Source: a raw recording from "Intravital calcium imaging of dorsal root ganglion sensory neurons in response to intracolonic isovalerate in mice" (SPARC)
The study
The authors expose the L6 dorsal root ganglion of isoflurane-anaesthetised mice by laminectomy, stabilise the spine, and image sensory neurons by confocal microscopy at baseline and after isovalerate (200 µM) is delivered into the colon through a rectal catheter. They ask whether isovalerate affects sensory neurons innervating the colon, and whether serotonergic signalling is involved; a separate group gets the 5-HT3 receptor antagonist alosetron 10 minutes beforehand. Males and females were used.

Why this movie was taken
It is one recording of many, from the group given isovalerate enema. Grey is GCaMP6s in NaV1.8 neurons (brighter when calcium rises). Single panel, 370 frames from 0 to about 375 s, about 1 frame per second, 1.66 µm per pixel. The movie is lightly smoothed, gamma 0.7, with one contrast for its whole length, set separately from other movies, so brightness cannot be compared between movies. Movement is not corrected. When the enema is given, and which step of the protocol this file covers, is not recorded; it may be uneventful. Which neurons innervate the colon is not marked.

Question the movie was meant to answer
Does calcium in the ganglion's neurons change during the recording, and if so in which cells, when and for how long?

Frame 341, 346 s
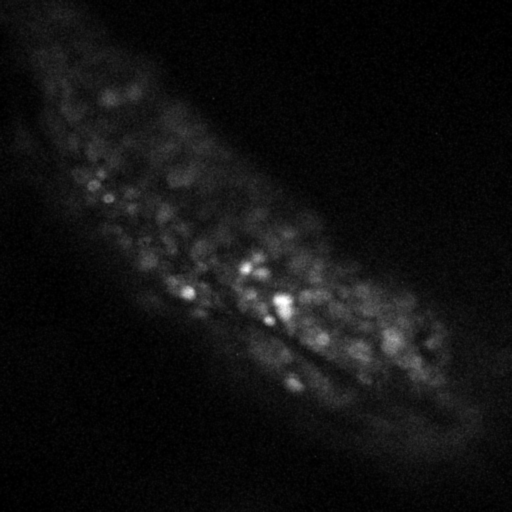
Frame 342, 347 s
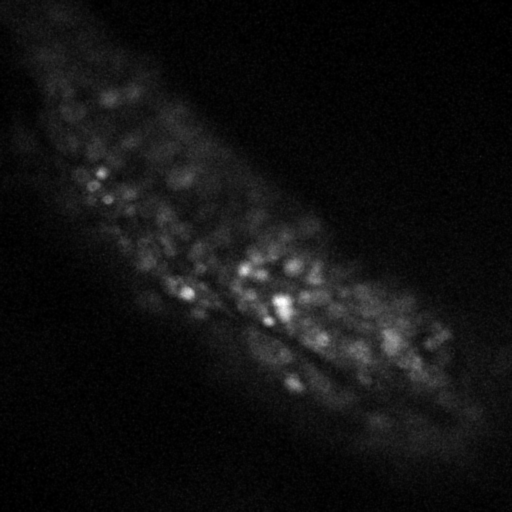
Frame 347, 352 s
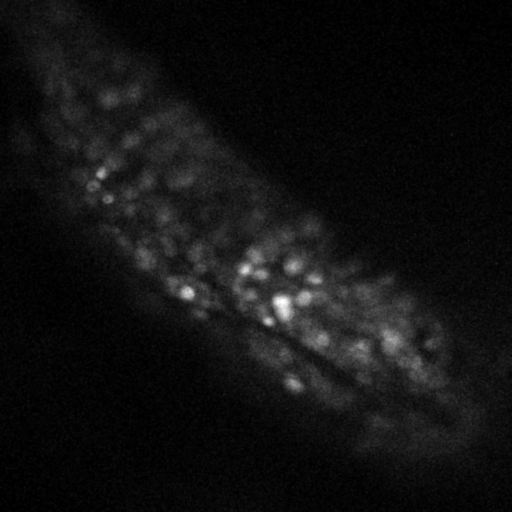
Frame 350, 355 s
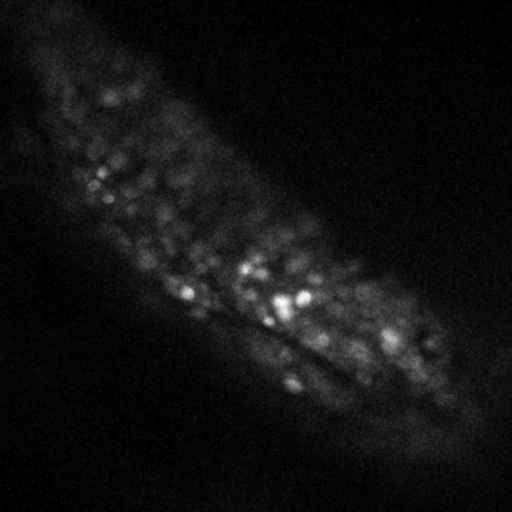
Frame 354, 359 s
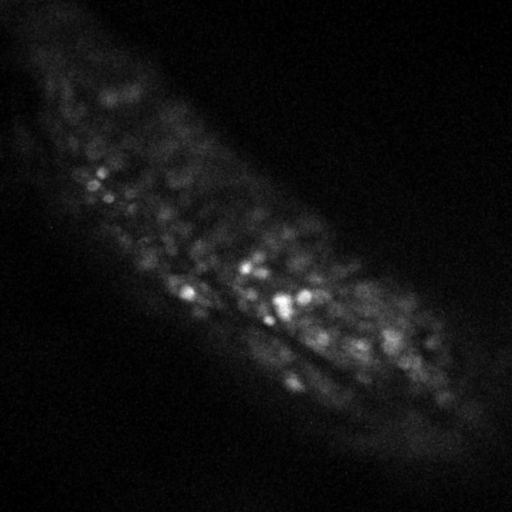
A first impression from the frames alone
Largest joint calcium rise comes in two pulses, not one. Notes: at least a dozen neurons rise at 346-352 s. Onsets group at about 346-348 s and again at 350-352 s. The soma between cluster and edge cell peaks at 348 s, falls by 350 s and rises again by 352 s. The margin soma and the soma touching the pair join only in the second pulse. The sheets agree: at 347 s several somata around the cluster are raised and the pair-touching soma is not; by 352 s it is. The pair and cluster stay fixed. The 248 s event also has a second phase: the edge cell climbs at 249-252 s, and the margin and small dimmer-end somata refire at 256-259 s. Inference: a repeated peripheral drive, such as two contractions or a volley with an afterdischarge, recruits higher-threshold cells second.

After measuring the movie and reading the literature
Sensory neurons light up together, twice, seconds apart
In one anaesthetised mouse, 18 sensory neurons scattered across a spinal ganglion brightened together and about four seconds later 14 did, 8 of them for the second time, which suggests a shared drive that came twice; its source was not tested, and the idea that harder-to-excite cells join second was not supported.

What drove these cells, and whether the drive came from an organ, could not be tested: pressure, muscle activity and enema time were not recorded. What follows concerns one event in one recording.

Sensory neurons of this L6 ganglion mostly fire singly. Near the end, 18 of 57 measured somata start to brighten at frames 341-343 (346-348 s) and 14 at 345-347 (350-352 s), 8 of them in both. Between the pulses, new calcium entry averaged over the active cells falls almost to nothing. Jittering each cell by up to three frames almost never gives so clear a pair (p 0.000-0.004), and in somata picked without regard to the event, 14 and 12 of 67 start in the two windows against at most 8 by chance. The soma between cluster and edge peaks, falls and peaks again as described.

Processing is unlikely to have made this. The movie is a single stream of about one frame per second, neither projected nor excerpted; the light smoothing is small beside a soma and I undid the gamma. The ganglion is still and in focus at frames 344-351, and the second rise is visible in unregistered frames. One frame per second does limit timing, and whether each pulse is one volley or several cannot be seen. Frame 352 and several later ones are displaced.

Several measurements limit the reading. Smaller rises follow, and new cells do not peak in the second pulse: 4 first start at 346-347 and 6 at 348-350. The second pulse is mostly refiring. The second phase of the 248 s event is real in single cells but no more than chance as a population event (3 of 67 against 2.4). The tight doublet recurs in 0 of 5 other movies; one other mouse has a looser pair nine frames apart, 4 of 7 cells shared, and three movies had too few active cells to test well.

A common drive arriving at least twice fits best. A pelvic source is plausible because L6 carries most colorectal afferents, but backfiring from the spinal cord would look the same. That higher-threshold cells join second is not supported: 4 of 6 late joiners fired in the smaller 248 s event, 3 in its first frames, though 2 did not, and the reversed order is not significant (rho -0.49, p 0.056, n 16).

The dataset record mentions neither synchrony nor pulses. The nearest work shows synchronous ganglion activity after nerve injury. What is left as new is one doublet across an L6 ganglion with no recorded nerve injury: a new case of a known kind.

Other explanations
1. Motion, focus or display artefact: <5% for the two main pulses. Changes are soma-shaped and cell-specific, and quiet tissue is steady; the tail from 352 is exposed. The pulses are also visible by eye in undifferenced, unregistered frames, but the statistics were not repeated without registration. 2. One prolonged drive with each cell bursting at its own interval: about 15%. Against: jitter test. For: the tail of onsets, no peak of new cells in pulse 2, event picked post hoc. 3. Antidromic firing from dorsal horn population bursts: about 15%; known in slices (PMC9539274), not distinguishable here. 4. Vessel movement or local coupling: about 8%; active cells are spread over 700 µm and that work saw no clustered firing in uninjured ganglia, but vessels were not measured and surgery may irritate tissue. 5. Isovalerate itself: cannot tell, enema time unknown.

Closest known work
Nearest: PMC9908980 (opened, passages): synchronised DRG calcium activity in L4 of awake mice after spared nerve injury, driven from the injured nerve and reduced by lidocaine. Same: many DRG somata co-active. Differs: nerve injury, L4, awake, pairwise correlations. Left as new: one ganglion-wide doublet in L6 of an anaesthetised mouse with no nerve injury recorded; in the passages read no such doublet is described. PMC12140901 (opened, passages): clustered firing of adjacent neurons with vessel movement after nerve injury, none in uninjured ganglia; here cells are spread out. PMC9539274 (opened, passages): dorsal horn population bursts with afferent backfiring in slices; a possible mechanism. PMC6513768 (opened, passages): 791 colorectal afferents, 90.8% in L6, high- and low-threshold classes under graded distension; the way threshold should be tested. PMC11017743 (opened, passages): spontaneous L4 activity by GCaMP6s, notes that imaging allows coordinated patterns to be examined. PMC6625980 (opened, passages): sparse spontaneous DRG activity under anaesthesia. Searches cover titles and abstracts of open papers only, and the last search was refused, so absence in print is not proved.

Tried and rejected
Stricter onset detector with local-maximum exclusion: 6, 6, 0, 4, 4, 2 onsets in 342-347; the 0 at 344 is partly due to exclusion, so not used for the dip test. Spread along the ganglion in pulse 1: none. Regular 3-4 s train from rises at 342, 346, 349, 352: not claimed, later rises small and 352 displaced. 4-5 s train in Image1 of the same mouse: no clean shared pulses. Population-wide second phase of the 248 s event: 3 against 2.4 by chance. Fixed recruitment order: not supported. Failed or empty calls: 1, 19, 23 (redone as 4, 20-22, 27) and 36 (no searches left). Not run: the two-pulse statistics on unregistered frames; a vessel-motion measurement. Not runnable: pressure, EMG, enema timing, nerve or root block.

